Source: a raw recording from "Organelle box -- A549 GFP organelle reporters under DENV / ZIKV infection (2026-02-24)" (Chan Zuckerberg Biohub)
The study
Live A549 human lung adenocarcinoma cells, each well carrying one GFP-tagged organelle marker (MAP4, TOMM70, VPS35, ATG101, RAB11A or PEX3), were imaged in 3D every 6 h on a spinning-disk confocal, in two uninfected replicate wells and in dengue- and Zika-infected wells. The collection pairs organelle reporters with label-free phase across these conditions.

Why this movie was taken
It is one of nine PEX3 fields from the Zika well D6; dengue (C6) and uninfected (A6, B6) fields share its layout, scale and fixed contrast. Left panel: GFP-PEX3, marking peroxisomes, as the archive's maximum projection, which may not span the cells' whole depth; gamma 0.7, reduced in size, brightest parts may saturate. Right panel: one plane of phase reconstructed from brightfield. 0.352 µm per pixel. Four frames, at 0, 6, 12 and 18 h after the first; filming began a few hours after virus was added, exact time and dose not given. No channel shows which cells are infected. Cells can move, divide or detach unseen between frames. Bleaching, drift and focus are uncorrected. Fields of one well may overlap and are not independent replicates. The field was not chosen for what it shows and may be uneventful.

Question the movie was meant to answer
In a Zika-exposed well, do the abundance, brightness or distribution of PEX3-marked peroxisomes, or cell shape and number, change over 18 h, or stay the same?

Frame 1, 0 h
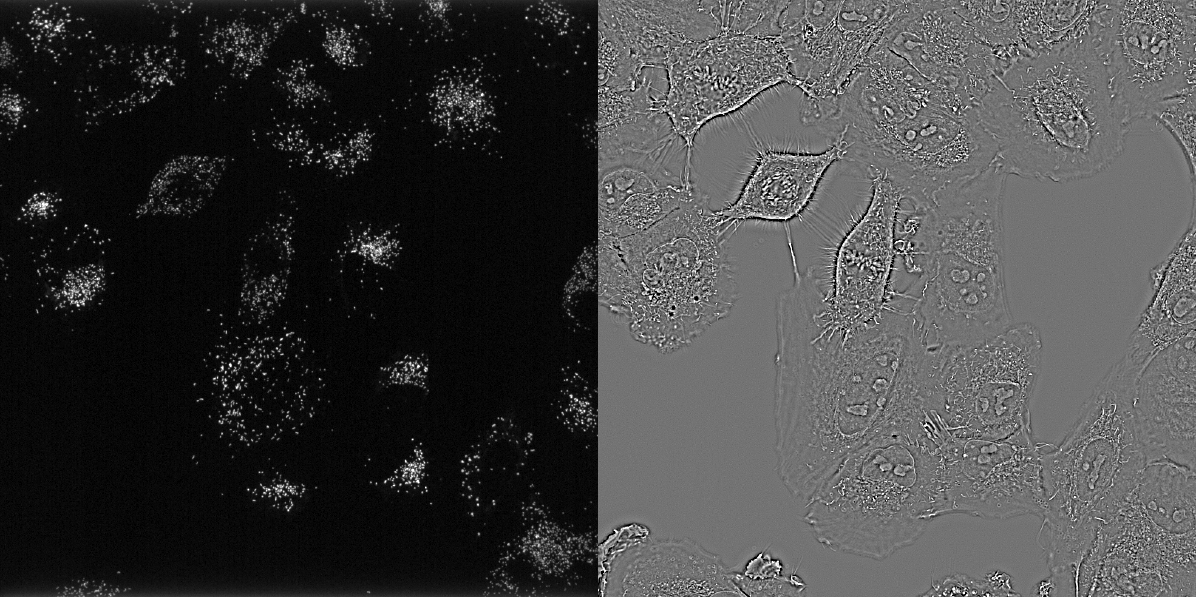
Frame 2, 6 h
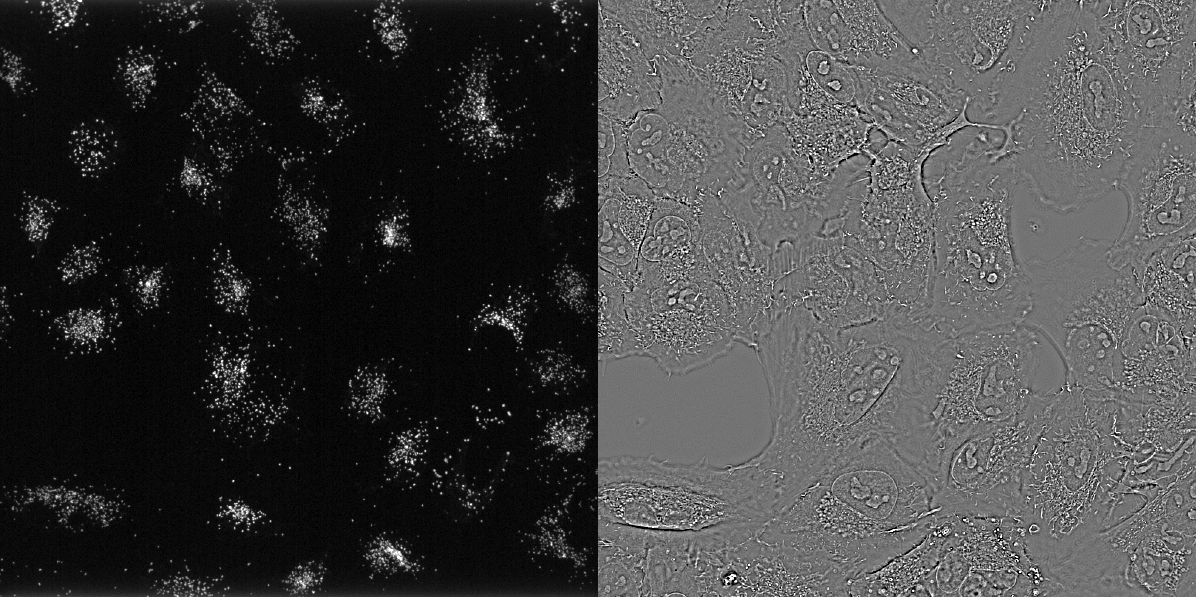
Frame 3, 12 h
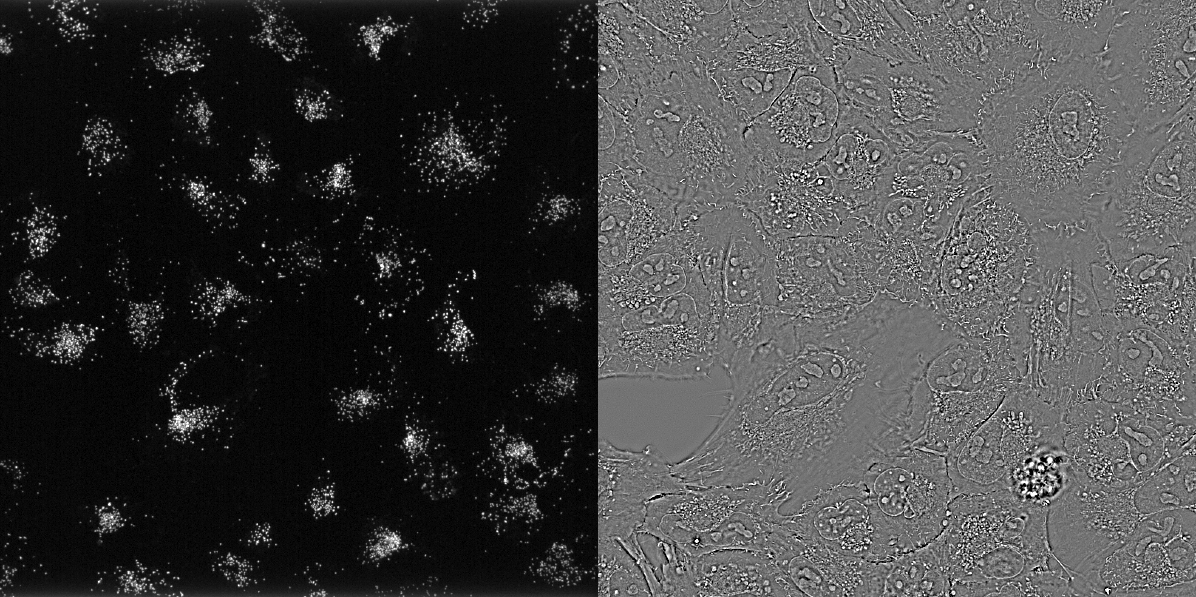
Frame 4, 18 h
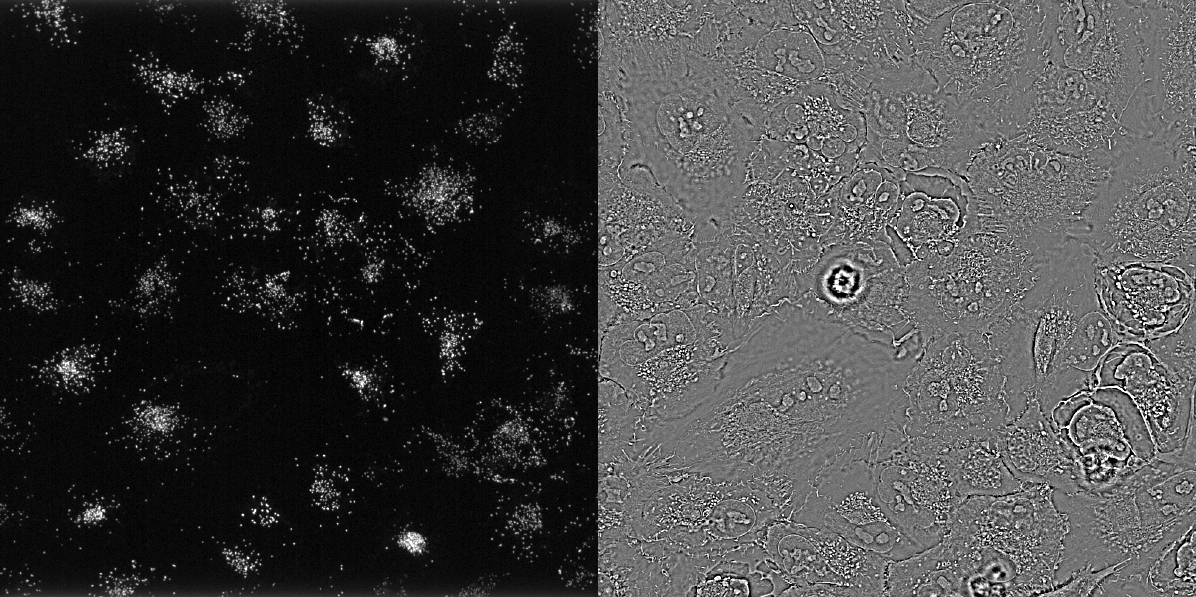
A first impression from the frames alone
Peroxisomes appear in an arc near the rim of a crescent-bearing cell, apart from its central cluster. Seen: at 18 h this cell's position holds a PEX3 cluster and, separated from it by a mostly empty strip, a thin curved row of puncta that roughly matches the arc of the thick outer border in phase. Inference: if the row lies in the outer rim, cytoplasm with organelles surrounds the crescent. That favours a vacuole inside the cell, or a host cell wrapped around an inner one, over an empty gap left by retraction. The earlier notes left these three readings open, and organelle position could separate them. The row could instead belong to an overlapping neighbour, because the projection and the single phase plane need not match in depth.

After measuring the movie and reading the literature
Peroxisome row hugs vacuole's nuclear side, not rim
In one Zika-exposed lung cell, a thin row of peroxisomes appears along the boundary between the nucleus and a large crescent-shaped clear compartment, not in the compartment's outer rim, and may simply lie in cytoplasm squeezed between the two.

At 18 h one cell in this Zika-exposed field holds a smooth crescent-shaped compartment capping its lobed nucleus. The first reader saw a thin arc of peroxisomes apart from the main cluster, and matched it to the thick outer border. What this needs but could not be tested here is depth (no z-stack), the nature of the compartment (no membrane or ER marker) and infection of the cell (no marker).

The arc is real in this one cell: its puncta are 101-234 grey over a background of 11 (SD 4.4), with a nearly empty strip below it. The location is wrong. At full resolution it lies on the crescent's inner wall, the contour between nucleus and lumen. GFP peaks within 1 px of that wall and is at background on the outer rim. The panels register to within 1 px, far less than the roughly 20 px between walls. A maximum projection could still place puncta from another depth on the wall; close tracking of the wall makes this less likely but does not rule it out.

This removes the premise of the interpretation. Puncta on the inner wall fit a vacuole in the same cell, an engulfed inner cell, or a gap left by retraction, so the arc does not separate them. Vacuoles are favoured by another Zika cell with several rounded lumens divided by septa. Similar compartments appear in 2 of 2 other Zika fields and were not seen by eye in 1 dengue and 2 uninfected fields. All Zika fields are from one well, so this is not replication.

Whether such rows are a general feature is unsettled. Six of seven Zika walls carried 3.3-9.8 puncta per 10 µm and one 2.0, against 0-2.9 on nine control edges. But walls were traced with puncta in view, and control edges were chosen away from clusters. In a count over ten lumens, the nucleus-facing wall exceeded the far wall in ten, some barely, and exceeded the neighbouring cluster-side flank in only seven. One lumen had 23 puncta projected over its interior. Nearness to the cluster may explain much of this.

The best reading is peroxisomes in a cytoplasmic film between nucleus and vacuole (about 60%, inference). Specific attachment is not excluded but has no direct support.

The record has no paper. Zika-associated ER-derived vacuoles are established (PMC6971992; also); the primary paper could not be opened. Published Zika-peroxisome work in the passages read concerns abundance. What remains new is one row's position, probably a geometric consequence of a known effect.

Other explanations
1. Cell-in-cell (entosis), row in the inner cell's edge: about 12%. For: an inner body with a thick border inside a space. Against: no crescent or second nucleus seen in the rim; septate lumens in another cell. The row does not exclude it.
2. Extracellular gap left by retraction, row under the retracted edge: about 12%. For: fits the inner-wall position equally well. Against: septate rounded lumens in another cell. Not tested in this cell.
3. Overlapping neighbour or depth mismatch: about 12%. For: maximum projection against one phase plane; puncta project over other lumens (main_C 23, Z0_1b 5, main_slit 4, Z4_1a 3). Against: match to the wall within about 1 px along the row.
4. Specific peroxisome-vacuole-membrane association: about 3%. Against: far wall of the same lumen nearly bare (2/583 px).
5. Noise or panel misregistration: about 1%.

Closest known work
Nearest opened: PMC6971992 (passages read), a review describing extensive ER-derived vacuoles and paraptosis-like death in Zika-infected cells, citing Monel et al. 2017. Same: large vacuoles with Zika. Differs: no peroxisome position in the passages read. Left as new: only the position of one peroxisome row on a crescent's nucleus-facing wall.
PMC5470047 (Monel et al. 2017): tried, not in the open collection, so known through citations only; it could already show this.
PMC7508361 (passages read): Zika-infected myoblasts with strong vacuolisation and nuclear alterations by EM; no peroxisomes in the passages read.
PMC9555206 (passages read): 88% of Zika-infected neural progenitors vacuole-positive.
PMC6678468 (passages read): Zika lowers peroxisome number; abundance, not position.
PMC8874546 (passages read): Zika capsid lowers peroxisome abundance in A549; abundance, not position.
PMC10907354, PMC7563411 (abstracts only): entosis, with a crescent-shaped outer nucleus and large entotic vacuole; no crescent nucleus seen here.
PMC7349056 (keyword search): Zika in A549; no mention of vacuoles.

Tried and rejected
Outer-rim placement: rejected by the profile across the traced rim. Panel misregistration: within 1 px. Random curve placement: 0 of 20,000, but a lenient null. Pooled lumen counts: nucleus-facing wall 33.7, flank 27.3, interior 15.5, far wall 10.1, far flank 7.4 per 1000 px; not used as proof, because one lumen (main_C) dominates and the cluster lies on the nuclear side. Nuclear-edge control: higher on Zika walls in 6 of 7, but selection was unblinded and one wall (2.0) falls within the control range. Emptiness of lumens: not consistent, so not used.

